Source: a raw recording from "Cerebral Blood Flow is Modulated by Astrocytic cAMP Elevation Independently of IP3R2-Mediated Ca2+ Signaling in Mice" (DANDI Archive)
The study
Astrocytes wrap brain blood vessels. The authors ask whether a rise in astrocyte cAMP changes vessel diameter, and whether this needs calcium release through the IP3 receptor type 2 (IP3R2). In test mice, cortical astrocytes express bPAC, an enzyme that makes cAMP under blue light.

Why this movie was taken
It is one of many recordings, here from the control group for the bPAC mice: male, 12 weeks, ketamine-xylazine anaesthesia. The file metadata list an Itpr2 mutant strain, so the exact genotype is unsure. A one-photon macroscope views somatosensory cortex from above. Albumin-mScarlet labels blood plasma. Left: fluorescence. Right: smoothed change from the first 18 s, -5% (black) to +5% (white), mid-grey none. Bright lines on both walls mean widening, dark lines narrowing; one of each means movement. Clip 0 to 119.2 s, 150 frames, each averaging four raw frames (about 0.8 s), part of a longer recording. Blue light 18.9 to 19.9 s; it leaks into the camera, so dimming then is artefact. Sideways shifts were corrected and broad brightness changes divided out; slow, even vessel brightening can come from background bleaching. Scale not recorded.

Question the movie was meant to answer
Does vessel diameter or brightness change after the blue-light pulse in a control mouse, and if so, where and when?

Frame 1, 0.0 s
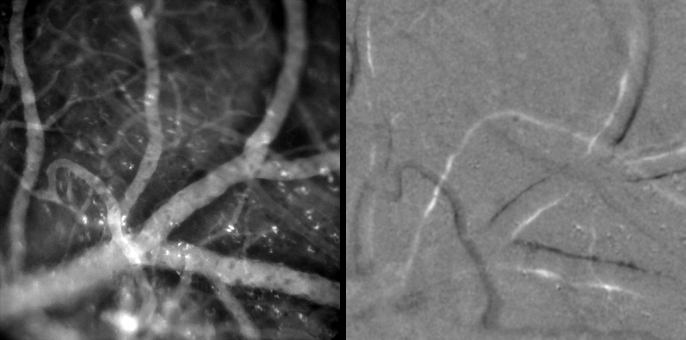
This is the surface circulation of the somatosensory cortex, outlined by albumin-mScarlet in the plasma. The wide, smooth trunks that join into a larger stem are probably veins draining the cortex. Thinner, winding vessels cross among them, and some are probably arterioles. Smooth muscle in arteriole walls sets their diameter and so local blood flow, while veins mostly follow passively. Beneath the surface, astrocyte endfeet wrap penetrating vessels and capillaries. The study asks whether astrocyte cAMP, made by bPAC under blue light, changes vessel diameter. This mouse is a control, so it shows what light, anaesthesia and spontaneous activity do by themselves.

No light has been given yet, but the vessels are not static. One thin, arching vessel is brighter than its 18 s average along most of its length, and the looping vessel near the venous junction is darker. They may be arterioles in opposite phases of spontaneous vasomotion, although a change in plasma signal or focus could look similar. The large veins show one bright and one dark wall, so they are displaced rather than wider or narrower. The two veins that meet from the right at the junction are offset toward the same side, while the left-hand and central veins hardly move, which suggests that the tissue deforms slightly rather than sliding as a whole. Any later response must exceed this resting variation.

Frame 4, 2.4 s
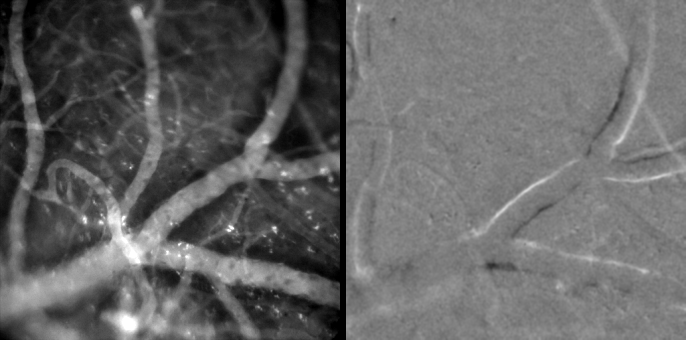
The large veins are being rocked from side to side, not changing calibre. Their bright and dark walls swap sides at every 0.8 s step, so 0.0 and 1.6 s match each other and 0.8 and 2.4 s show the reverse. Breathing, perhaps with the heartbeat, probably moves the cortex faster than this sampling can follow.

The two thin vessels behave differently. The brightening of the arching vessel fades steadily and is gone by 2.4 s, while the looping vessel loses its darkening within about 1.6 s. This weakens my earlier reading of opposite-phase vasomotion, which typically cycles over about 10 s. Brief shifts in the ratio of plasma to red cells are another possibility, since labelled plasma brightens a vessel and red cells displace it.

A straight, thin vessel crossing the right-hand vein has meanwhile brightened, first above the crossing and then below it. This could be plasma-rich blood passing through, or mild dilation. It precedes the light, so it is spontaneous.

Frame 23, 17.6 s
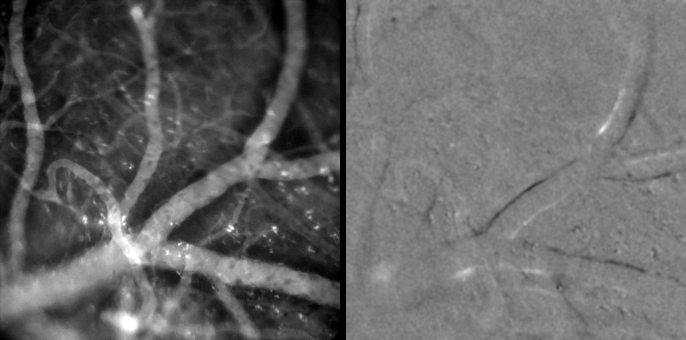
Before the light, the large veins keep shifting with the cortex without a sustained change in calibre. Their opposite-sign walls swap between 2.4, 4.8 and 7.2 s and again between 12.8, 15.2 and 17.6 s, consistent with a breathing or heartbeat rhythm undersampled here.

The thin vessels vary separately. A short vessel at the field's edge, beside the left-hand vein, brightens from 4.8 to 7.2 s. The arching vessel and its descending limb are dark along their length at 8.0 s and bright along the same path at 10.4 s. At 9.6 s the straight vessel crossing the right-hand vein and the looping vessel near the junction brighten along their length, and both have faded by 12.8 s. Because these vessels change across their width rather than as paired wall lines, passing shifts in plasma and red-cell content probably explain this better than dilation, though small diameter changes in such thin vessels could look alike. A weak trace of the straight vessel just below its crossing at 7.2 and 15.2 s appears when the veins are displaced as at 2.4 s, so motion or focus probably contributes.

At 17.6 s no sustained widening or narrowing is visible. A light response would have to outlast these brief swings.

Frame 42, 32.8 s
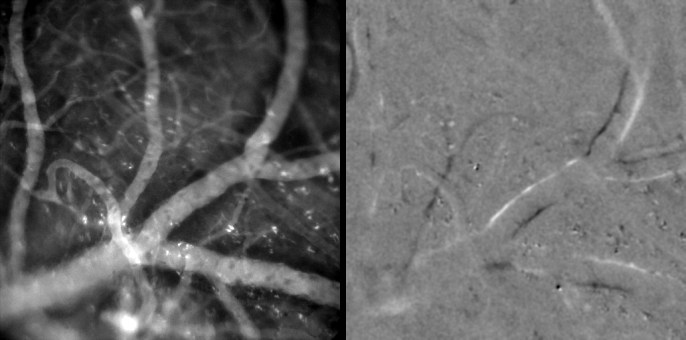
The blue-light pulse has come and gone without a sustained change in the calibre of the large veins. From 20.0 to 32.8 s their walls still pair one bright line with one dark line. The sides swap between 20.0 and 22.4 s and again between 28.0, 30.4 and 32.8 s, so the veins are still rocking with the tissue as they did before the light.

The looping vessel gives the first change after the pulse. It brightens from the loop over the venous junction and beyond from 20.8 to 24.8 s, by about 0.7%, and is back at baseline by 25.6 s. This lasts longer than its brief swings before the light, and the vessel crossing the left-hand vein brightens weakly with it. Blue light alone can relax surface arterioles, but not veins, in mice without light-sensitive proteins [PMC5290324], so a small light effect is possible. However, the looping vessel is no wider, and the straight vessel crossing the right-hand vein darkens over the same seconds, so passing shifts in plasma and red-cell content are at least as likely.

Later changes are out of step. At 25.6 s the arching vessel brightens while the straight vessel is still dark. By 30.4 s the straight vessel is bright, and at 32.8 s it remains so above the crossing, while the arching vessel's descending limb has turned dark.

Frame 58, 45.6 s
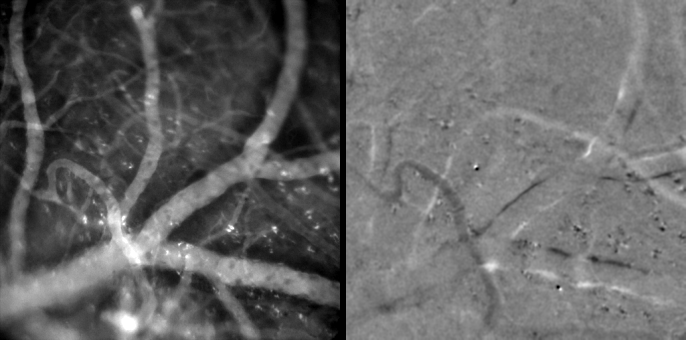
The strongest change now is in the looping vessel near the venous junction, which darkens across its width, from the loop over the junction and beyond, at 45.6 s. It shows only faint hints of this at 36.8 and 43.2 s. At the same time the arching vessel brightens along its length, continuing past the right-hand vein. This repeats the pairing seen at 0.0 s, before any light, so it is probably spontaneous. Opposite-phase tone in two arterioles is possible, but shifts in the plasma-to-red-cell ratio fit as well, because no paired wall lines show narrowing.

A long thin vessel, which passes under the arch and crosses the right-hand vein at its fork, brightens weakly from about 36 to 43 s, by about 0.5%, then dips to baseline at 45.6 s. Background bleaching may contribute to so slow a rise, but not to the dip. The straight vessel's brightening fades at 35.2 s, returns with gaps from 36.0 to 43.2 s, and is gone above the crossing by 45.6 s.

The large veins' swings shrink between about 35 and 43 s and then resume with the opposite timing, as expected if a breathing or heartbeat rhythm drifts against the frame rate. They still move without changing calibre. About 26 s after the pulse, no sustained light response is evident.

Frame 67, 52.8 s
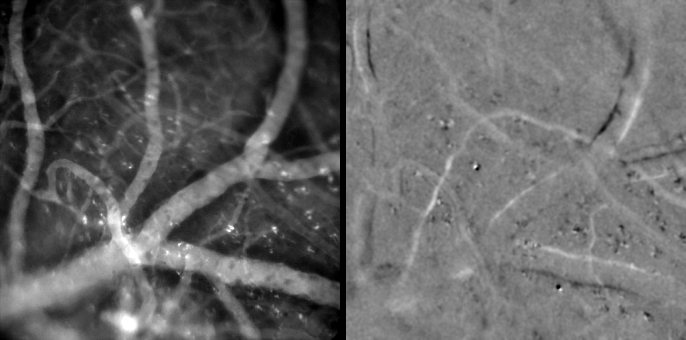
The looping vessel loses its darkening between 46.4 and 48.0 s, while the arching vessel stays bright and its descending limb strengthens to about 49 s and holds to 52.8 s. This weakens the idea of opposite-phase tone: the two vessels do not recover together, and such a fast recovery better fits a passing shift in plasma and red-cell content. The long vessel crossing the right-hand vein's fork brightens along its length at 48.0 s and stays weakly bright for most of the interval, whereas the straight vessel crossing that vein higher up has turned dark and stays so to 52.8 s.

A fine branch crossing the lower right vein also brightens, from a trace at 48.0 s to a peak from 50.4 to 52.0 s. The vessel it joins below the vein is bright at 49.6 and 50.4 s and fading by 51.2 s, while the branch fades more slowly. Plasma-rich blood probably passed through this connected pair, although brief dilation could look similar.

The large veins still pair one bright wall with one dark, so they move without changing calibre. Some 33 s after the pulse, these staggered changes do not resemble a shared light response.

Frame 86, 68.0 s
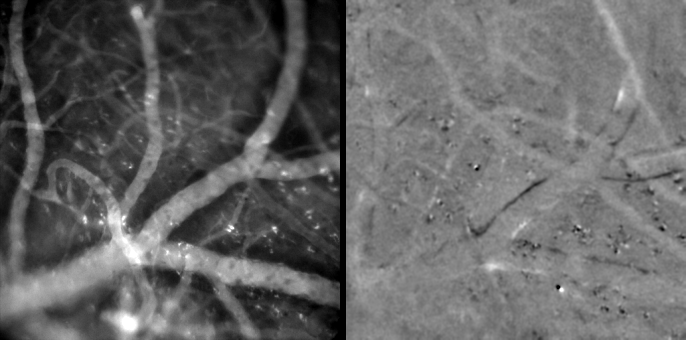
The thin surface vessels keep fluctuating independently, without a common response some 48 s after the pulse. The arching vessel loses its brightening by 55.2 s, and only a weak trace returns in its descending limb around 62.4 to 65.6 s. The looping vessel brightens from the loop over the venous junction and beyond at 57.6 s, is dark over the same path at 65.6 s, and has lost most of that darkening by 68.0 s. Its change of sign, again across the whole width, suggests alternating plasma-rich and red-cell-rich blood, although small swings in tone could contribute.

The straight vessel crossing the upper right-hand vein, dark since about 46 s, is still dark at 57.6 s but strongly bright by 66.4 to 68.0 s. Motion alone is a poor explanation, because the vein is displaced the same way at 60.8 s without that darkening. The long vessel crossing the vein's fork behaves differently: it stays weakly bright along its length, about 0.5% above baseline, for most of the interval.

The large veins still pair opposite-sign walls, reversing at 55.2, 57.6 and 68.0 s, so they move without a sustained calibre change.

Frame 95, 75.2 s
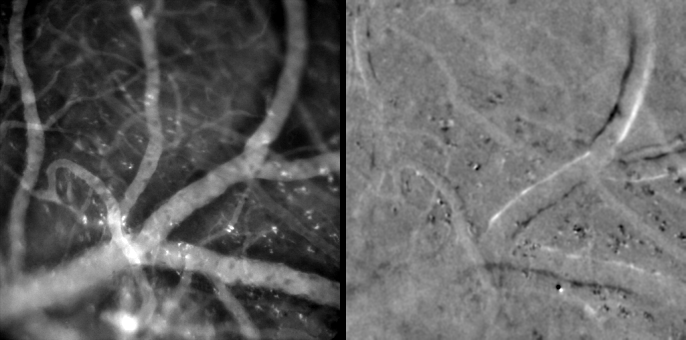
Two of the thin vessels change on different timescales. The straight vessel crossing the upper right-hand vein loses its brightening within about a second of 68.0 s. The long thin vessel crossing that vein at its fork brightens further, to about 1% above baseline, from 68.8 to 70.4 s on both sides of the fork. It dips at 71.2 and again at 72.8 to 73.6 s, and is back at about 0.7% by 75.2 s, so brief swings ride on the weak brightening it already carried. Motion alone cannot explain this, because the veins are displaced similarly at 68.8 and 73.6 s. A passing plasma-rich stretch could make each swing, but a weak rise that keeps returning points to a slower change in plasma content or tone.

The looping vessel shifts from faintly dark at 72.0 s to weakly bright at 75.2 s, but a dark edge beside it suggests that displacement contributes.

The large veins keep opposite-sign walls, reversing at 68.8, 72.8 and 73.6 s, so they rock without a sustained calibre change. About 55 s after the pulse, no shared light response is evident.

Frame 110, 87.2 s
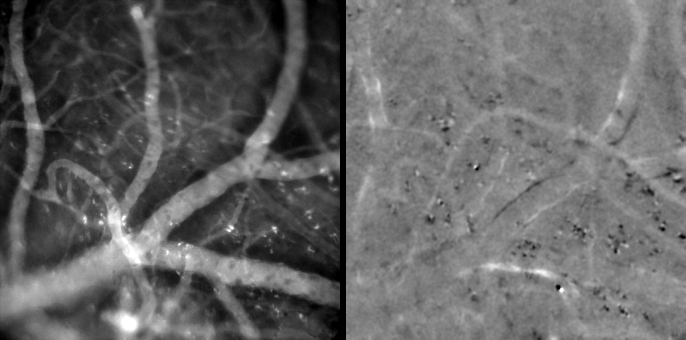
The looping vessel now carries a longer change, brightening by about 1% along the loop, over the venous junction and beyond from 76.0 to 83.2 s, weakening at 84.8 s and nearly gone by 88 s. It stays bright while the veins reverse position at 79.2 s, so displacement matters less here than I suggested at 75.2 s, and its walls stay the same distance apart. The long vessel crossing the right-hand vein's fork is bright over a similar period, most completely at 79.2 and 82.4 s, and is faint by 87.2 s. The arching vessel brightens mainly as these fade: its descending limb appears at 84.8 s and the arch itself is clearer at 87.2 s.

This staggered sequence probably reflects plasma-rich blood reaching different branches, though several seconds of brightening could also include slow swings in arteriolar tone. The large veins mostly keep opposite-sign walls. At 87.2 s the lower right vein has a bright lower wall without a clear dark partner, but one frame cannot establish widening. Some 67 s after the pulse, no shared, sustained light response is evident.

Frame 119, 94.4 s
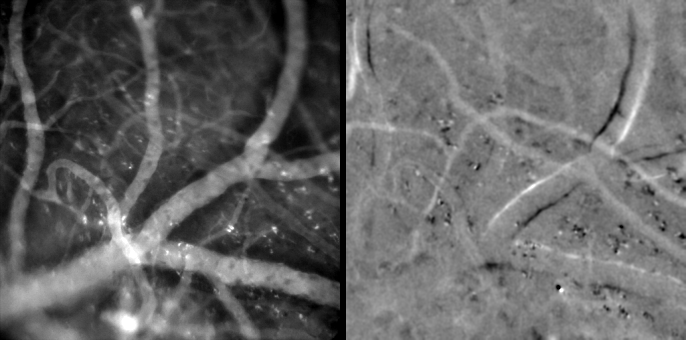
Several thin surface vessels are now bright at once, about 74 s after the pulse. The arching vessel's brightening nearly disappears by 89.6 s, returns weakly at 91.2 s and is clear from 92.0 s, extending past the right-hand vein by 94.4 s. The long thin vessel that crosses this arch and then the vein's fork falls close to baseline from 90.4 to 92.8 s and brightens along its length at 94.4 s. The short vessel at the field's edge peaks with it, while a thin vessel crossing the left-hand vein has been brightening more gradually. Displacement alone is a poor explanation, because the right-hand vein sits similarly at 89.6 s without these brightenings.

Plasma-rich blood may have reached these branches together from a shared supply, or their tone may have relaxed slightly. The delay and earlier recurrences favour spontaneous variation over a light response, though later frames must show whether it lasts.

The bright lower wall of the lower right vein at 87.2 s was not widening that lasted: by 88.0 s its upper wall is bright instead. The other large veins mostly rock with opposite-sign walls.

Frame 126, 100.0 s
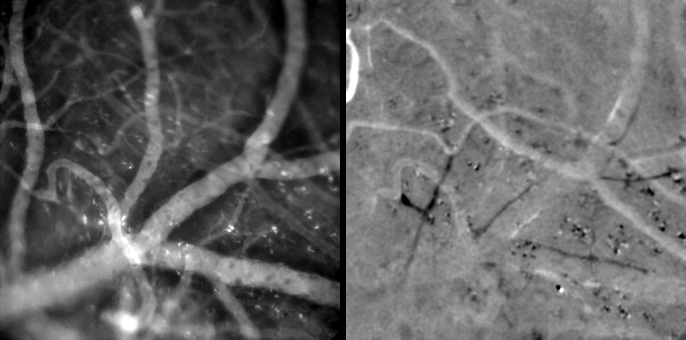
The shared brightening at 94.4 s only partly lasts. By 96.0 s the long thin vessel is back to its earlier weak level and the arching vessel is faint before returning at 97.6 s, while the vessel crossing the left-hand vein keeps its signal. From 98.4 s the thin vessels take opposite signs. The long vessel brightens strongly along its length, and the short vessel at the field's edge, near its upper end, rises fastest, to nearly 4% above baseline by 100.0 s. Over the same steps the arch's descending limb darkens, joined by 99.2 s by a side branch at the foot of the looping vessel. These changes persist at 100.0 s although the veins have switched position, so displacement cannot explain them.

The thin vessel crossing the left-hand vein and the arch stay bright up to their meeting point with the descending limb, but the limb is dark below it. Red cells and plasma can divide unequally at a branch [PMC7571285], so red-cell-rich blood may have entered this limb and side branch, though brief narrowing could look similar.

The large veins still mostly show opposite-sign walls. About 80 s after the pulse, these divergent changes argue against a shared light response.

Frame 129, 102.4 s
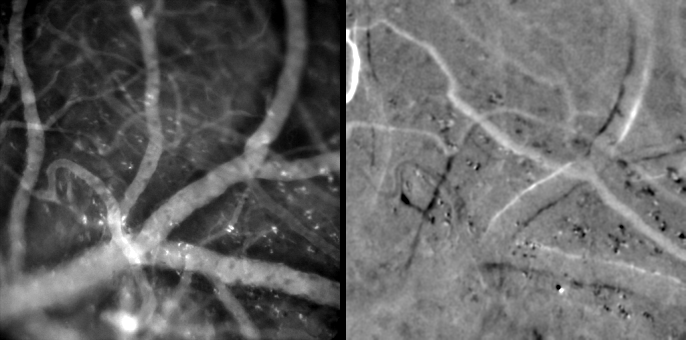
The thin vessels are holding their divergent state rather than switching again. The long vessel crossing the right-hand vein's fork stays bright along its length from 100.0 to 102.4 s and is still gaining, to about 2% above baseline, while the arch's descending limb and the side branch at the foot of the looping vessel stay dark. Both changes have now lasted about 4 s through every reversal of the veins, so displacement cannot explain them. Blood in surface arterioles typically travels millimetres per second or faster [PMC9191662], so a single passing plasma-rich stretch, as I proposed earlier, is a weaker explanation here. A continuing uneven split of plasma and red cells between branches, or a slow difference in arteriolar tone, fits better.

Other changes are briefer. The looping vessel is bright over the venous junction and beyond at 100.0 and 100.8 s and back to baseline by 101.6 to 102.4 s, and the straight vessel crossing the upper right-hand vein is bright at 100.8 s.

The large veins again pair opposite-sign walls, so they rock without sustained widening. Some 82 s after the pulse, the opposite signs still argue against a shared light response.

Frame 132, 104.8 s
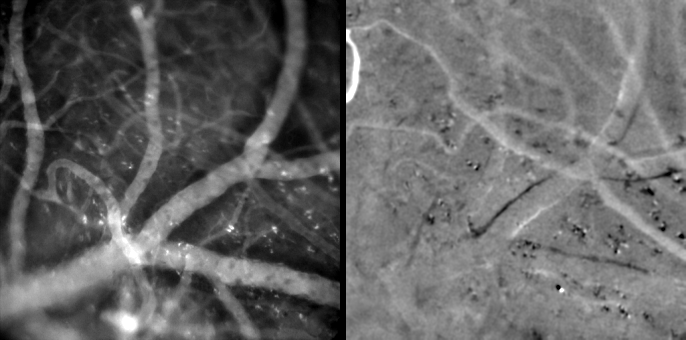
The dark half of the divergent state weakens while the bright half mostly holds. The arch's descending limb returns almost to baseline and the side branch below the looping vessel loses most of its darkening by 104.0 s, while the long vessel is at its brightest so far. At 104.8 s the long vessel dims along its length, more before the vein's fork than beyond it, but remains well above baseline. The veins sit similarly at 103.2 s, when it was brighter throughout, so displacement does not explain this.

These separate time courses weaken the idea of one uneven plasma split feeding both changes. Independent changes in red-cell content or slow swings in arteriolar tone could produce them, but no paired wall lines show a diameter change.

At 104.8 s the arch is brighter past the right-hand vein, as is the straight vessel crossing the upper part of that vein. Both are fainter at 104.0 s, so motion may contribute. The large veins reverse their opposite-sign walls at every step, rocking without sustained widening. About 85 s after the pulse, no shared light response is evident.

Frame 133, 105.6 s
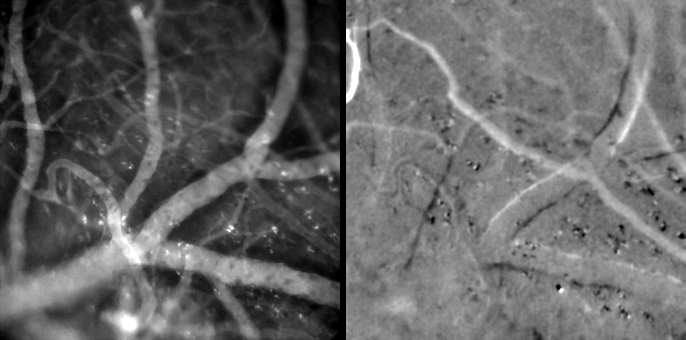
The divergent state returns in full: the long vessel crossing the right-hand vein's fork is again strongly bright on both sides of it, and the arch's descending limb has darkened once more. Since the dimming of the long vessel was brief, motion or focus may have caused it, and it is weak evidence for independent recovery. The long vessel's strong brightening, in place since 98.4 s, has outlasted many vein reversals. A slow rise in its plasma fraction could sustain it; relaxation of its wall muscle could too, but its walls have not moved measurably apart, which makes relaxation alone less likely.

The arch itself has faded, as has its continuation past the right-hand vein, supporting a motion contribution there. The large veins have swapped their opposite-sign walls, so they are displaced rather than widened. About 86 s after the pulse, no shared light response is evident.

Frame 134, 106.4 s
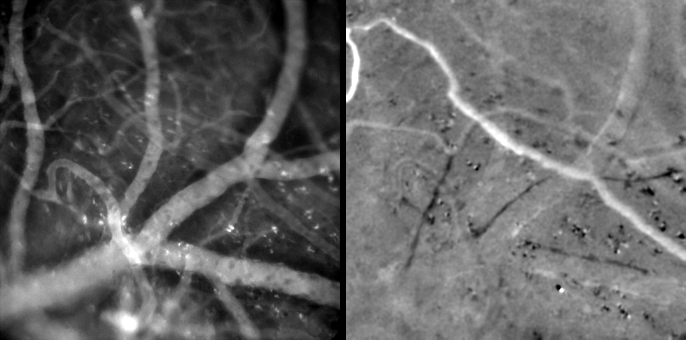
The long vessel crossing the right-hand vein's fork is still gaining signal: its brightening, strong since 98.4 s, reaches about 3% above baseline on both sides of the fork at 106.4 s, most of all before it. The veins have reversed again, which should return them to about their 104.8 s position, when this vessel was dimmer, so sideways motion alone does not explain the gain. The vessel now stands out from its surroundings by roughly half again to twice as much as before the light, yet its width is unchanged within about 7%. Dilation large enough to deepen the plasma column that far should push the walls apart, so fewer red cells and more plasma in this vessel are a more likely cause than wall relaxation alone.

The arch's descending limb stays dark, so the opposite-sign pattern persists. The arch's continuation toward and past the right-hand vein faintly returns, as at 104.8 s, which fits a recurring motion effect.

The veins' swapped walls show displacement, not sustained widening. At about 87 s after the pulse, one branch's growing signal still does not make a shared light response.

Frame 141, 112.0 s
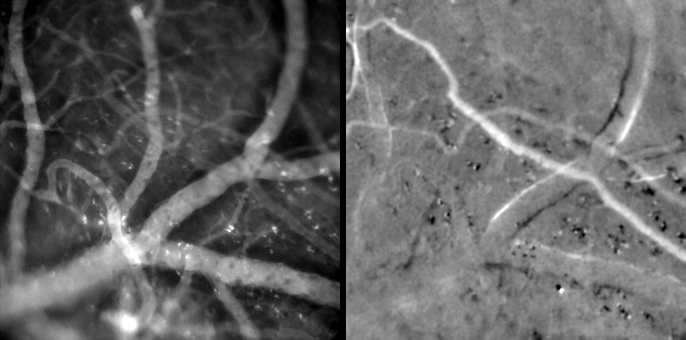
The long vessel crossing the right-hand vein's fork holds its brightening, now about 14 s old, but the opposite change in the arch's descending limb pauses. The limb is dark through 109.6 s, near baseline at 110.4 s, briefly bright at 111.2 s and faintly dark again at 112.0 s. The short vessel at the field's edge, bright since about 98 s, falls to about half its peak by 109.6 s while the long vessel stays bright. One plasma split or one supply setting all three is therefore less likely, and separate changes in red-cell content or wall tone are more so. The gain I described at 106.4 s does not continue: the long vessel is weaker at 108.0 and 110.4 s and strong again at 112.0 s, so it fluctuates around a plateau.

Other branches change briefly. The straight vessel crossing the upper right-hand vein brightens at 108.0 and 108.8 s, and the arch and its continuation past that vein brighten at 111.2 s.

The large veins keep swapping opposite-sign walls, so they rock without sustained widening. About 93 s after the pulse, one persistently bright branch does not make a shared light response.

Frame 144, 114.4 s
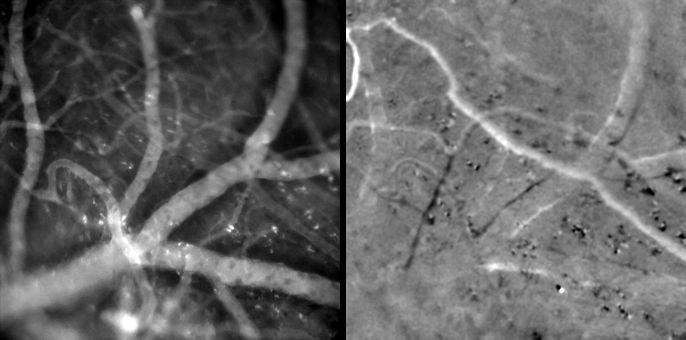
The long vessel crossing the right-hand vein's fork stays bright on both sides of it, now for about 16 s, while the arch's descending limb darkens again. The limb is dark from 112.8 s and more completely so by 114.4 s, with the side branch below the looping vessel dark too. At 113.6 s the veins sit much as at 112.0 s, yet the limb is darker, so displacement alone does not explain this.

The short vessel at the field's edge near the long vessel's upper end is recovering from its low at 108.8 to 112.8 s and is strongly bright again by 114.4 s, and the vessel crossing the left-hand vein has stayed bright throughout. A shared supply is possible, though the edge vessel's dip was not matched in the long one. More plasma, perhaps with some wall relaxation, could sustain these signals, with reduced tone or plasma fraction less clear for the limb.

The large veins swap walls at each step, without sustained widening. About 95 s after the pulse, these opposite changes still do not resemble a shared light response.

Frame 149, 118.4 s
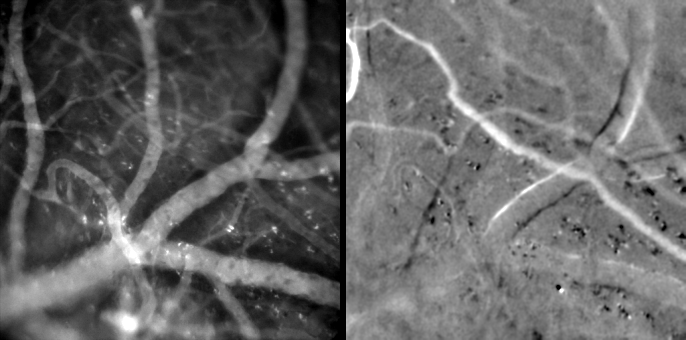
The long vessel crossing the right-hand vein's fork keeps its raised plasma signal, now strong for about 20 s and through every vein reversal, and the short vessel at the field's edge and the vessel crossing the left-hand vein stay bright with it. The opposite change is fading: the arch's descending limb is dark to 116.0 s but weaker from 116.8 s, and its side branch returns toward baseline. Because 117.6 s lacks the darkness of 116.0 s while the long vessel has hardly changed, partly separate control of the vessels regains some support.

The straight vessel crossing the upper right-hand vein brightens from 116.8 s and holds through the next two reversals, so displacement alone does not explain it. More plasma or relaxing wall muscle could raise these signals, but no paired bright walls show dilation.

The large veins still rock without sustained widening. Nearly 100 s after the pulse, this control shows staggered, probably spontaneous changes. The longest is the long vessel's, weakly raised on and off since about 36 s and strongly since 98.4 s, about 78 s after the pulse; one recording cannot exclude a late local effect.

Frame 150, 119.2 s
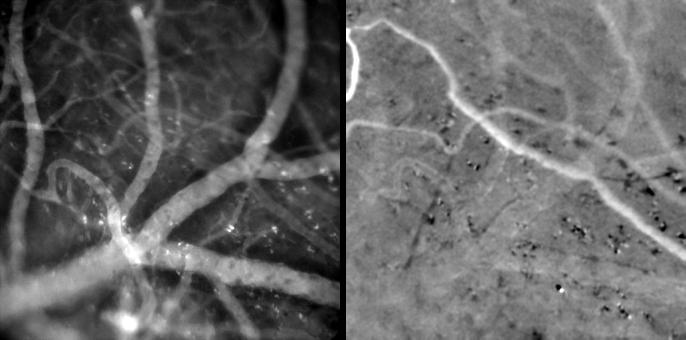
The large veins pass close to their resting position in this last step, which gives the clearest check on their calibre. The strong opposite-sign walls of 118.4 s nearly vanish at 119.2 s instead of swapping sides, and no paired bright or dark walls replace them. Over the last 20 s their mean widths stay within about 1.5% of those before the light, no more than their spontaneous wander. About 99 s after the pulse, the veins are therefore neither clearly wider nor narrower than before it.

The long vessel crossing the right-hand vein's fork stays bright along its length with the tissue almost realigned, as does the short vessel at the field's edge. This further weakens displacement as the cause. The signal fills the vessel and peaks at its centre without pushing the walls apart, which favours more plasma and fewer red cells over relaxation of wall muscle, though a small dilation could hide within it.

The arch brightens slightly and its continuation past the right-hand vein becomes clearer, but one step may reflect motion or focus. The descending limb remains only weakly dark. This control thus ends with spontaneous-looking, branch-specific variation and no shared light response, though a late local effect cannot be excluded.

